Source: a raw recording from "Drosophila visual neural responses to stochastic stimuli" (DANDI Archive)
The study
The authors altered ion channel expression in single cell types of the fly's motion-detection circuit, to ask how the timing of excitatory and inhibitory inputs relates to the speed tuning of the direction-selective neurons T4 (light edges) and T5 (dark edges).

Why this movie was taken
It is one of many recordings, not chosen for its content. By its label (T4T5_GC6f_Mi1) it is a genetic control: Mi1 driver, no manipulation. Mi1 is an excitatory input to T4. The optic lobe of a living female Drosophila was imaged by two-photon microscopy (930 nm); T4 and T5 carry GCaMP6f, brighter when calcium rises. Left: fluorescence, fixed contrast. Right: dF/F against each pixel's 25th percentile in this clip, black -55.0%, white +495.7%, dim pixels damped. The clip covers 0 to 59.69 s, the first 780 of 11199 raw frames, 4 averaged per frame (about 0.31 s, assuming 13 Hz; the series header says 3 Hz, taken as an error). Visual stimuli were used in the session, but what was shown here is not stored. Stripes or uniform flicker are probably stray stimulus light. Motion correction may leave black margins or jumps. Scale, orientation and the identity of individual structures are not given.

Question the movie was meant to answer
How does calcium in T4 and T5 neurons of a control fly behave over time during a visual stimulus session, and where in the field does it change?

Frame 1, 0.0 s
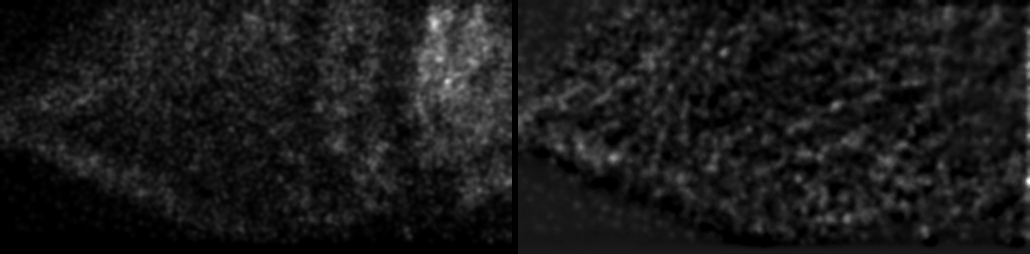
T4 and T5 neurons are the first direction-selective cells in the fly's motion pathway. From other work, T4 dendrites in medulla layer 10 compare excitation, from Mi1 and Tm3 among others, with differently timed and spatially offset inputs, several of them inhibitory, so that light edges moving one way depolarise the cell most. T5 does the same for dark edges in the lobula. Both send axons to the lobula plate, where four layers each receive one preferred direction. Depolarisation opens voltage-gated calcium channels, and GCaMP6f reports that entry with a lag of tenths of a second. The study asks how input timing sets speed tuning; with Mi1 unmanipulated, this fly supplies the normal reference.

The population now appears near rest: dF/F is a fine scatter with no coherent patch or layer lit, and much of that grain is probably photon noise rather than single terminals firing. Resting GCaMP fluorescence is strongest in one compact region, set off by a dark gap from a broad, dim, tapering field. Because that region shows little elevation in dF/F, its brightness probably reflects densely packed labelled processes or steady calcium, not a response under way. These may be different T4/T5 compartments, but which ones cannot be assigned here.

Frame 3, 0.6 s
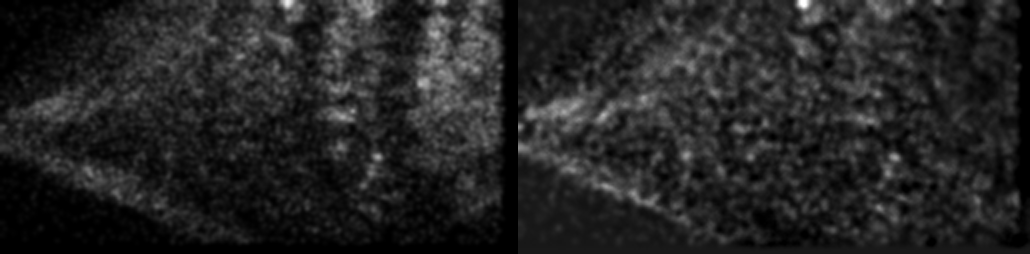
The T4/T5 tissue shifted in the imaging plane here, and calcium probably rose with it. Within 0.3 s the upper margin of the tapering field flashed as a bright strip, already fading at 0.6 s, while the lower margin became better defined and small puncta emerged in the band beside the compact region. The corrected field also lost a strip at its edge, so brain movement has brought some different processes into focus.

Movement alone explains this poorly. Whole-field fluorescence climbs by about 30% in 0.6 s, with the punctate band and broad field rising by more than half while the compact region gains only about 7%, so a general gain change is unlikely. Three other flies of the dataset brighten by about 10-25% over the same first frames, which suggests a shared start-up event, probably the onset of the display or of scanning, driving some T4 and T5 processes.

The very bright spot at the upper edge at 0.6 s could be an active terminal or a structure moving into view. The earlier "near rest" reading is less secure, because displacement also affects that frame's dF/F.

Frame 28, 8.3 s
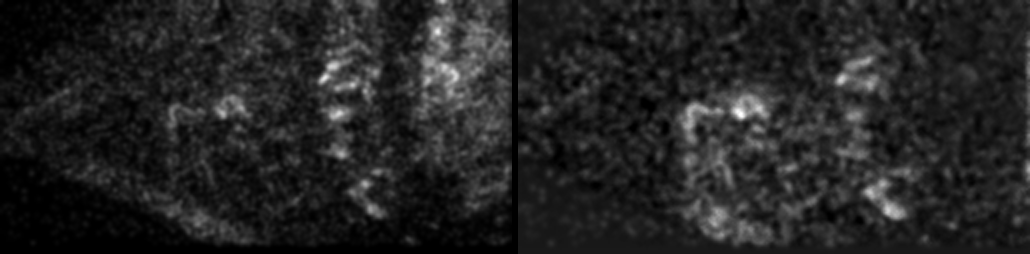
A selected subset of T4/T5 processes has now been driven to open calcium channels, the second response in the clip. The first came early: a cluster near the upper edge of the broad field brightened from about 1.2 s, was strongest near 2.8 s and was gone by about 4 s, and a punctum in the punctate band, nearer the lower margin, peaked at 1.5-1.8 s. The tissue was displaced for part of that time, but the cluster stayed lit after the displacement eased, so calcium entry is likely. One small site in the band then stayed weakly active for about 2 s, from 4.9 to 7.1 s, while the rest was quiet.

By 8.3 s, GCaMP6f had brightened in several clusters along the band, and in a patch, a thin bent process and a lower cluster within the broad field, none of them the early cluster. The rise took at most about 1.2 s and the tissue outline barely moved, so synaptic drive explains it best.

Neighbouring processes stay dim, as expected if only cells with a suitable receptive field, contrast polarity and preferred direction were excited. Near-simultaneous onset in separate places could reflect several cells, or different compartments of the same ones. The compact region gains only about 10%.

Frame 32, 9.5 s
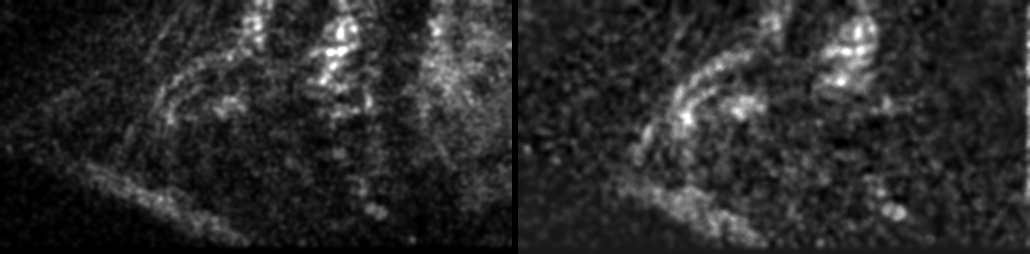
The active set of T4/T5 processes is now shifting along the tissue, probably because a light edge is crossing neighbouring receptive fields. Background light outside the tissue, probably stray light from the display, has been climbing since about 8.3 s, and it climbs at the same time in three other flies, so the scene is brightening. T4 responds to moving brightness increments and T5 to decrements (PMC5582866), so most of the processes lit here are probably T4.

In the punctate band, GCaMP6f first brightened in mid-band clusters, then by 8.9 s in new puncta farther from the lower margin, while those nearer that margin faded to one remaining spot. Several puncta stayed in place as neighbours switched on or off, and the tissue held its position, so sequential calcium entry explains this better than drift. Since these neurons are retinotopic, neighbouring columns would be recruited in turn.

In the broad field, the bent process gave way by 8.9 s to nearly parallel curved processes, which by 9.5 s reached a newly bright cluster near the band's active end. These could be axon branches or neuropil layers. The patch beside them stays active and the lower margin brightens strongly without moving, so that strip is probably responding too. The compact region is raised by about 13%.

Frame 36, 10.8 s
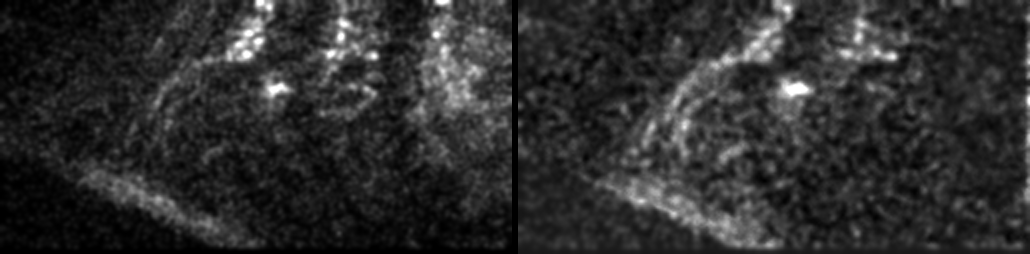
Calcium entry is passing from one small group of T4/T5 processes to another. The patch beside the curved processes faded between 9.5 and 10.5 s, while a compact site closer to the punctate band went from barely detectable at 9.8 s to the strongest dF/F in the field by 10.8 s. Its climb over about 1 s is longer than the rise GCaMP6f alone would usually impose, so calcium entry probably continued, with excitation building or more neighbouring processes joining. The site stayed in place as it brightened, which argues against sideways drift, though refocusing could still contribute.

The mid-band clusters weakened after 9.8 s and the spot near the lower margin was lost, so the earlier drive has largely left those processes. The curved processes dimmed at 10.2 s, then partly recovered as the cluster at their upper end brightened by 10.8 s. This staggered turnover fits a stimulus moving across retinotopic receptive fields, but successive local flashes could produce it too.

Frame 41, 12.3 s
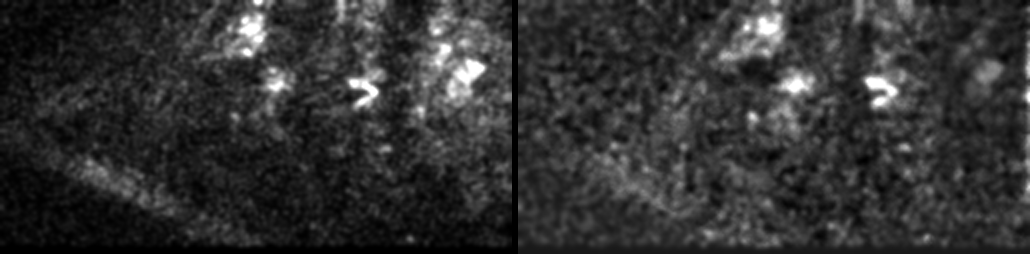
Calcium entry is now concentrating in a few T4/T5 processes while others recover. In the punctate band, activity has crossed from one column of puncta to its neighbour. The column farther from the compact region, driven until about 11 s, has largely faded, and a hooked process mostly in the column facing the compact region, barely visible at 10.8 s, lit up by 11.1 s and became much brighter by 12.3 s. Its fixed shape suggests one neurite or a few touching ones, and its climb over more than a second implies sustained or repeated excitation. Puncta in the same column nearer the lower margin appeared briefly from 11.4 s. A change of column means that different processes have been recruited, rather than the same ones being retraced. If these columns are lobula plate layers, which is only a guess, the stimulus may have changed direction; the display light paused near 11 s before brightening further, which fits a second stimulus step.

The compact site dimmed at 11.1 s, then regained strength, suggesting renewed drive. The curved processes and lower margin faded unevenly, as calcium clearance would produce. The compact region has risen as a whole to about 50% above its earlier level after allowing for stray light, with two bright patches, so it is responding too, later than the band and muted in dF/F by its high baseline.

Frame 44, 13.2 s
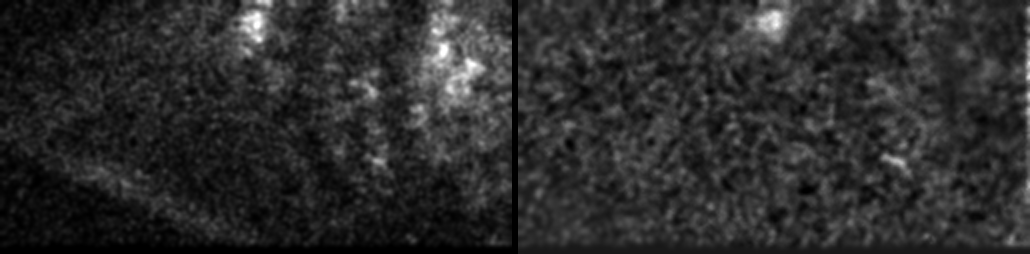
The driven T4/T5 processes are now losing excitation almost together, and calcium is being cleared back toward baseline. The hooked process held most of its signal until 12.6 s, then fell steeply by 12.9 s and was nearly gone in dF/F at 13.2 s. That drop over a few tenths of a second is about as fast as GCaMP6f normally decays, so calcium entry probably stopped near 12.6 s. The compact site began fading earlier, and the small patch in the compact region also faded. Faint resting fluorescence remains where the hook was, so lost drive explains this better than tissue leaving focus, though a small depth change could add to it.

The cluster at the curved processes' upper end shrank but stays active, suggesting longer drive or slower clearance there. One short streak in the punctate band, nearer the lower margin, brightened at 13.2 s; a single frame cannot show whether recruitment is continuing. The near-common decline fits a stimulus ending or leaving these receptive fields, possibly helped by inhibition.

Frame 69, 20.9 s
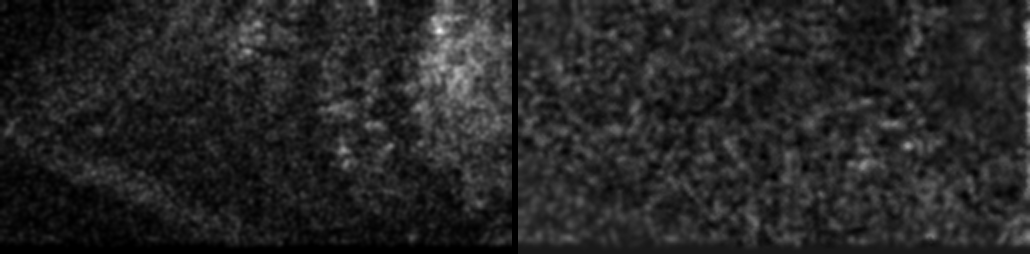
The T4/T5 population returned to rest while the scene stayed bright, and a few processes are now being driven again as it starts to dim. The cluster at the curved processes' upper end, still strong at 13.2 s, was nearly gone in dF/F by 14.5 s. The short streak in the punctate band also failed to spread. From 15.7 to 19.7 s no group of processes stays lit, although background light outside the tissue held at its high level. This is what motion detectors should do: steady brightness does not drive them, while moving changes in brightness do. The persistence of that light without calcium activity also argues that it comes from the display and not from scattered GCaMP6f fluorescence.

The compact region lost most of its bright spots by 15.7 s but stayed roughly 10% above its earliest level, which fits high resting fluorescence with a smaller active component on top.

At 20.3-20.9 s several puncta in the band nearer the lower margin brighten weakly, along with a faint trace of the upper cluster. The background light has just begun to fall, so this is probably the first drive from a darkening edge, reaching T5. It barely exceeds the noise in dF/F, so confidence is low, but the tissue did not move.

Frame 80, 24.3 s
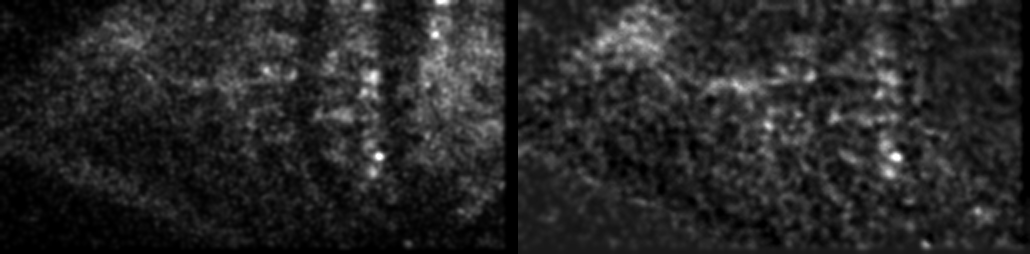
A new set of T4/T5 processes has been driven to open calcium channels as the scene darkens, just as the tissue also moved. Background light fell a first step between about 20.5 and 22 s, when the weak puncta came and went, and began a second, larger fall near 23.4 s. Those puncta were therefore probably a small first part of the response. Faint puncta along the band's edge facing the compact region appeared at 23.1 s, before the displacement at 23.7 s, when streaks, a bright lower margin and a lost edge strip show the tissue shifting.

By 24.3 s, GCaMP6f is strong in that row of puncta, in a broad patch near the upper margin and in thin processes running from the patch toward the band. The upper-margin patch was silent while the scene brightened at 8-13 s, and the curves, upper cluster and lower margin that dominated then are weak now. This swap fits T5 processes answering a dark edge where T4 processes had answered a light one, from the known preferences of the two cell types (PMC5582866).

The compact region shows no matching rise. New processes entering focus could inflate the response, and the movement could reflect the fly's own behaviour.

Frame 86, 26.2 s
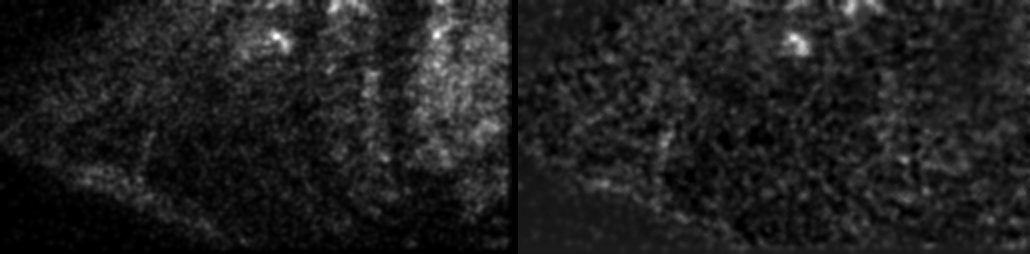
The T4/T5 processes driven at 24.3 s are shutting down in sequence while a different small group switches on. After allowing for the in-plane shift, the patch near the upper margin, the thin process beside it and the upper puncta of the row facing the compact region all peak together near 24.3-24.6 s. The puncta of the same row nearer the lower margin peak slightly later, at 24.6-25.2 s, then fade from 25.5 s and are nearly gone in dF/F by 26.2 s. Excitation therefore passes down that column toward the lower margin within about half a second, as a moving edge would produce, and the fade that follows fits calcium clearance. Background light falls to nearly its lowest level over the same interval, so the edge is a dark one and these are probably T5 processes.

By 26.2 s, GCaMP6f is strong in a compact cluster in the broad field, faint at 25.8 s, and at the band's upper edge. The cluster sits where the first response of the clip appeared at 1.2-3.4 s, so it probably reflects calcium entry there again. However, paired bright and dark strips along the lower margin at 24.9-25.2 s mark the greatest displacement, and a thin process near that margin emerges from 25.8 s, so refocusing may contribute to the losses and gains.

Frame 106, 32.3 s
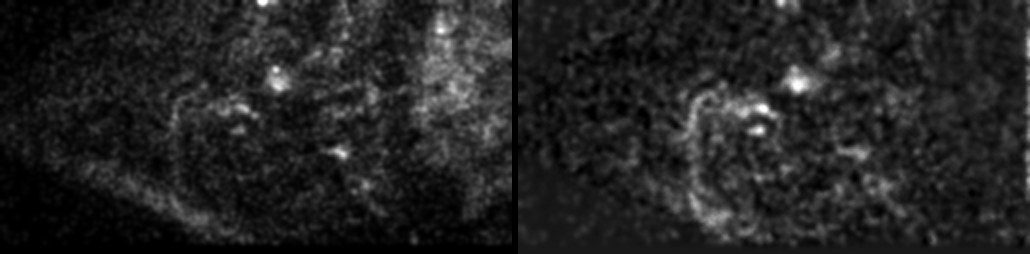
The T4/T5 population completed its dark-edge response, rested in the dark, and is now driven again as the scene brightens. The broad-field cluster stayed bright through 28.6 s and was gone by 29.2 s, so its drive lasted more than 2 s and then ended quickly. The thin process near the lower margin was strongest around 27.1-27.4 s and faded while that margin remained visible, making a calcium transient somewhat more likely than the refocusing suggested earlier, although the tissue shifted again at 27.1-28.3 s.

After quiet at 29.2-30.2 s, with background light at its lowest, a faint arc and small spots appeared by 31.4 s. By 32.3 s that light is rising, and GCaMP6f is strong along a long curved process reaching toward the lower margin, in two clusters beside it, in a compact site and in a few band puncta. The continuous curve suggests calcium rising along a neurite or a bundle. Curve, patch and compact site were also active during the brightening at 8-13 s and quiet or weak during the dimming, so they probably belong to T4 cells answering a light edge. The compact region is only about 13% above its early level, so brightening is selective.

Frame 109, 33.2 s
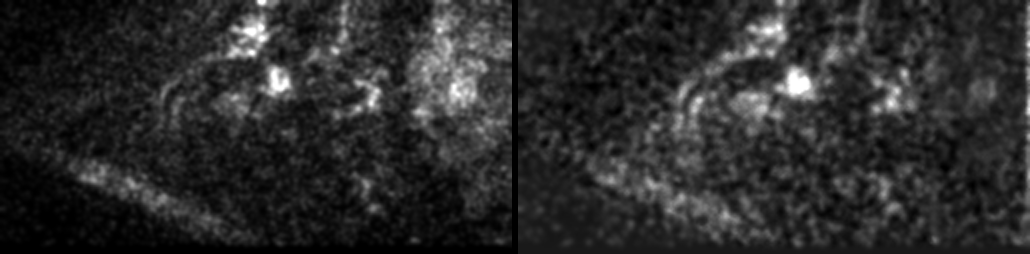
The excitation is moving through the T4/T5 processes again while background light climbs, probably because a light edge is crossing neighbouring retinotopic receptive fields. The long curved process lost its lower stretch by 32.6 s as a second, roughly parallel process appeared outside it. By 32.9 s both were lit farther toward a cluster near the upper margin, faint at 32.6 s and strong by 33.2 s. In the punctate band, the bright spot at 32.3 s faded while a hooked group farther from the lower margin switched on.

The same sites were used at 8-13 s, but the timing differs. There the patch, curves and compact site followed one another over about 3 s; here the compact site, curves and upper cluster all peak together near 33.2 s. The band column farther from the compact region, dominant at 8.3-10.8 s, is now weak, at roughly a third of its earlier strength, while the column facing the compact region is as strong or stronger relative to it. The stimulus therefore shares its polarity with the earlier one but probably differs in direction or path.

The sites stay in place, so drift is unlikely. The compact region has risen by about 40% within a second, so it is responding as well, although its high baseline leaves only one faint dF/F spot.

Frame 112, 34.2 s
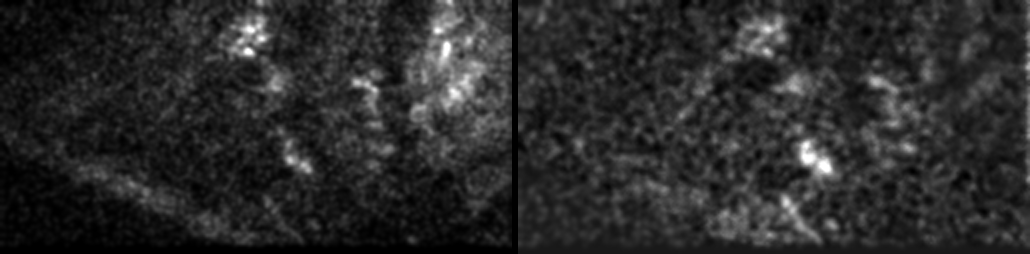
Calcium entry is passing to T4/T5 processes closer to the lower margin as the earlier set loses its drive. The compact site fades steadily without moving, and the curved processes hold until 33.5 s, then fade mostly by 33.8 s, leaving the upper cluster weaker but active. At 33.5 s a new spot appears, joined by a thin link to the fading patch. It is strongest at 33.8 s, when two neighbours beyond it become visible; by 34.2 s it has faded and those neighbours dominate dF/F. Handover between fixed sites argues for sequential excitation rather than drift, probably of adjacent columns or parts of one neurite.

In the punctate band, the hook sharpens, then weakens as puncta brighten toward the same margin. The compact site now falls where it rose after 9.5 s, and the spots between it and the lower margin had no strong counterpart then, so the stimulus is probably related to the earlier one without being the same. A thin process reaches the lower margin at 34.2 s. It lies well along the margin, beyond the active spots, so it is a different neurite from the one seen after 25.8 s; it lights as the handover arrives nearby, which fits calcium entry better than refocusing.

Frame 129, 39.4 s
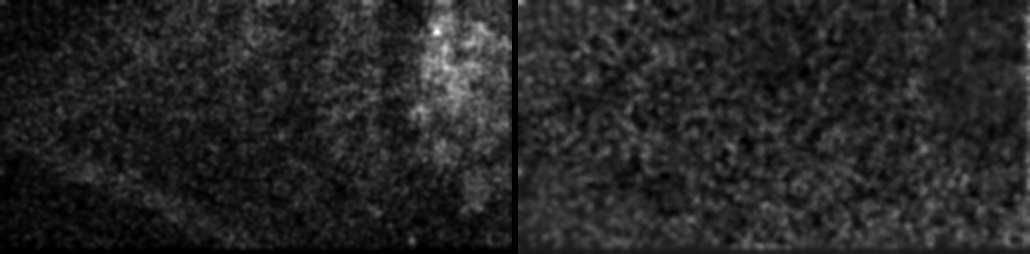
The T4/T5 population has finished its response and returned to rest while the scene stays bright. The paired neighbours that dominated at 34.2 s were gone within a second, while calcium entry moved to band puncta nearer the lower margin, strong from 34.5 to 35.7 s, continuing the handover in that direction. The upper cluster and the compact site beside it dimmed around 34.8-35.1 s and rebrightened together at 36.0 s. Background light paused over the same interval and then rose again from about 35.7 s, so a second stimulus step renewing the drive explains the rebound better than refocusing. The cluster and band then faded unevenly: both were weak at 36.9 s, a trace remained in the band at 37.5 s, and no process stands out in dF/F by 39.4 s.

A two-part response with late puncta toward the lower margin also occurred at 8-14.5 s, again as the display brightened, which strengthens the case for a programmed series of light edges. The compact region stayed about 38% above its early level until 36 s and then relaxed to about 12%, keeping its diffuse glow but few bright spots. The lower margin dims as the response ends and does not move, so it probably lost calcium as well.

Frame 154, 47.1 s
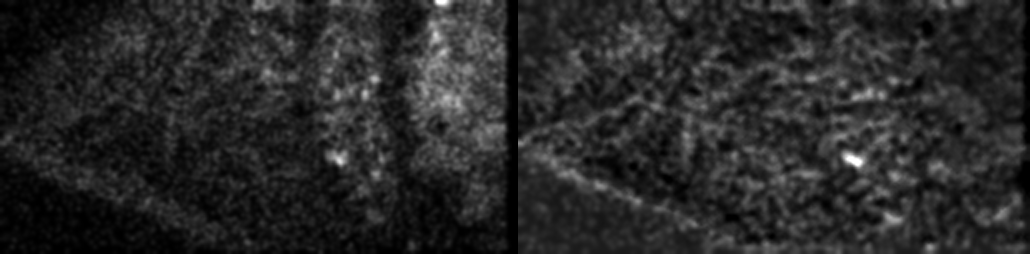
The T4/T5 population rested in steady light, then a restricted group of punctate-band processes was strongly driven as the scene began to darken. During the rest, the upper cluster stayed weakly brighter from about 41 to 44 s and was gone by 44.6 s, so calcium entry there was weak, local and not tied to a visible change in light.

Background light falls from about 44.6 s, and by 45.8 s GCaMP6f is strong in a row of merged puncta with a thin process reaching into the broad field, in puncta farther from the lower margin and in a patch near the upper margin. The continuous process suggests calcium rising along a neurite as well as in terminals or dendrites. Drive then passes toward the lower margin within one band column: the farthest puncta peak near 45.5 s, the merged row at 45.8 s and a site nearer the margin from 46.5 s, which still dominates at 47.1 s. The order is clear before the field loses its edge strip at 47.1 s, so refocusing does not create it, though displacement may exaggerate the last losses.

The upper-margin patch also lit during the dimming at 24.3 s, so it is probably T5. The band differs: then the column facing the compact region led, and now its neighbour does, which suggests a dark edge moving in another direction. The compact region does not respond.

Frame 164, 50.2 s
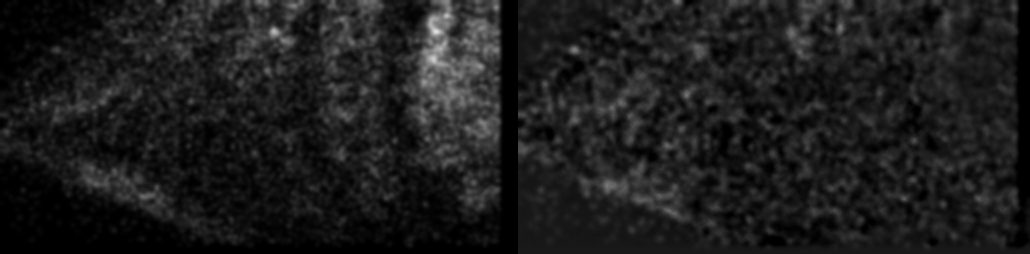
Calcium entry passes to the band column facing the compact region, then to a separate broad-field group, before most of these T4/T5 processes recover. The site dominant at 47.1 s weakens as two adjoining puncta in that column, farther from the lower margin, peak at 48.0 s. The upper one is still lit at 48.6 s, when a small group nearer the margin brightens, and the row is nearly quiet by 49.5 s. Background light slowed its fall near 46-47.5 s and then dropped to its lowest by 49.7 s, so this second column probably answers a second dark step.

A broad-field cluster is bright by 48.6 s and gains a neighbouring branch by 49.5 s, so its drive lasted longer. A thin process reaching the lower margin also appears then. Band-edge row, then cluster and thin process, follow the same order as at 24.3-27.1 s, about 23 s earlier, and the cluster also lit at 1.2-3.4 s. All three came as the scene darkened or was dark, so these are probably T5 processes recruited by successive dark edges.

By 50.2 s only a weak cluster remains. The tissue is displaced again, which may have helped to reveal the thin process and hastened its loss. The compact region again gives no response.

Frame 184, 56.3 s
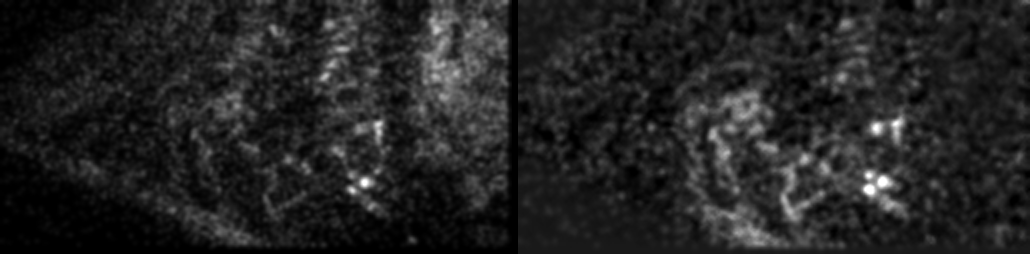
The T4/T5 population rested for about 3 s in the dark, then a selected set of processes was strongly driven as the scene started to brighten. The remaining broad-field cluster brightened briefly at 50.8 s and was gone by 52.3 s, so its calcium entry had not quite ended at 50.2 s. No group stays lit from 52.3 to 55.4 s, while background light is at its lowest.

By 56.3 s, within about 0.9 s, GCaMP6f is strong in long curved processes with a patch beside them, in a bent process reaching toward the punctate band, and in tight band puncta, the brightest nearer the lower margin. The continuous bend suggests calcium rising along a neurite. Curved processes, patch and band puncta also lit at 8.3 and 32.3 s, each time as the display began to brighten, so a light edge driving T4 is the likeliest cause. The pattern is closest to the one 48 s earlier, with puncta lit at both ends of the band and the compact site still silent, whereas at 32.3 s that site was already active. The stimulus therefore probably alternates between two versions that share polarity.

The compact region is raised by only about 6%. The tissue outline is steady, so refocusing contributes little.

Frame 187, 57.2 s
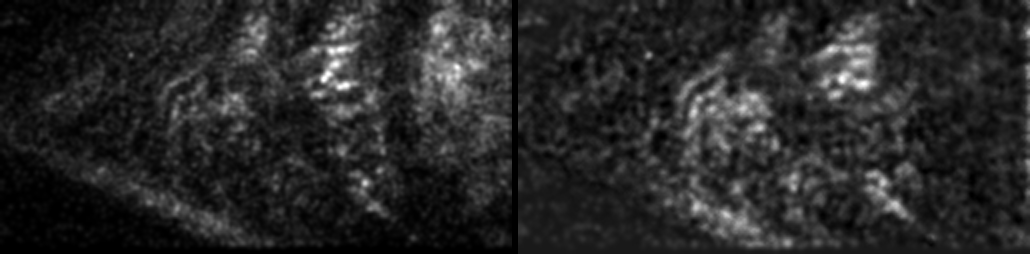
Excitation is again moving through neighbouring T4/T5 processes, away from the lower margin. In the punctate band, the pair of sites midway along faded by 56.6 s while a faint group farther from that margin was rising. This group became a bright hook by 56.9 s and several parallel streaks by 57.2 s. The brightest puncta near the lower margin held until 56.9 s, then fell sharply, leaving a thin streak, so drive briefly overlapped at both ends of the band.

In the broad field, the bent process lost its signal within about 0.6 s. The inner curve gave way to an outer one, and by 57.2 s parallel curves were lit farther toward the upper margin, with the patch beside them still active. This repeats 8.6-9.2 s almost frame for frame, 48 s later. At 32.3-33.2 s the same broad-field processes lit, but with the compact site already strong and the far band column weak, so that was a related response and not the same one. Calcium entry this reproducible points to one light-edge stimulus shown again, with these cells answering it reliably. Background light is rising meanwhile. The compact region has begun to climb, by about 17%.

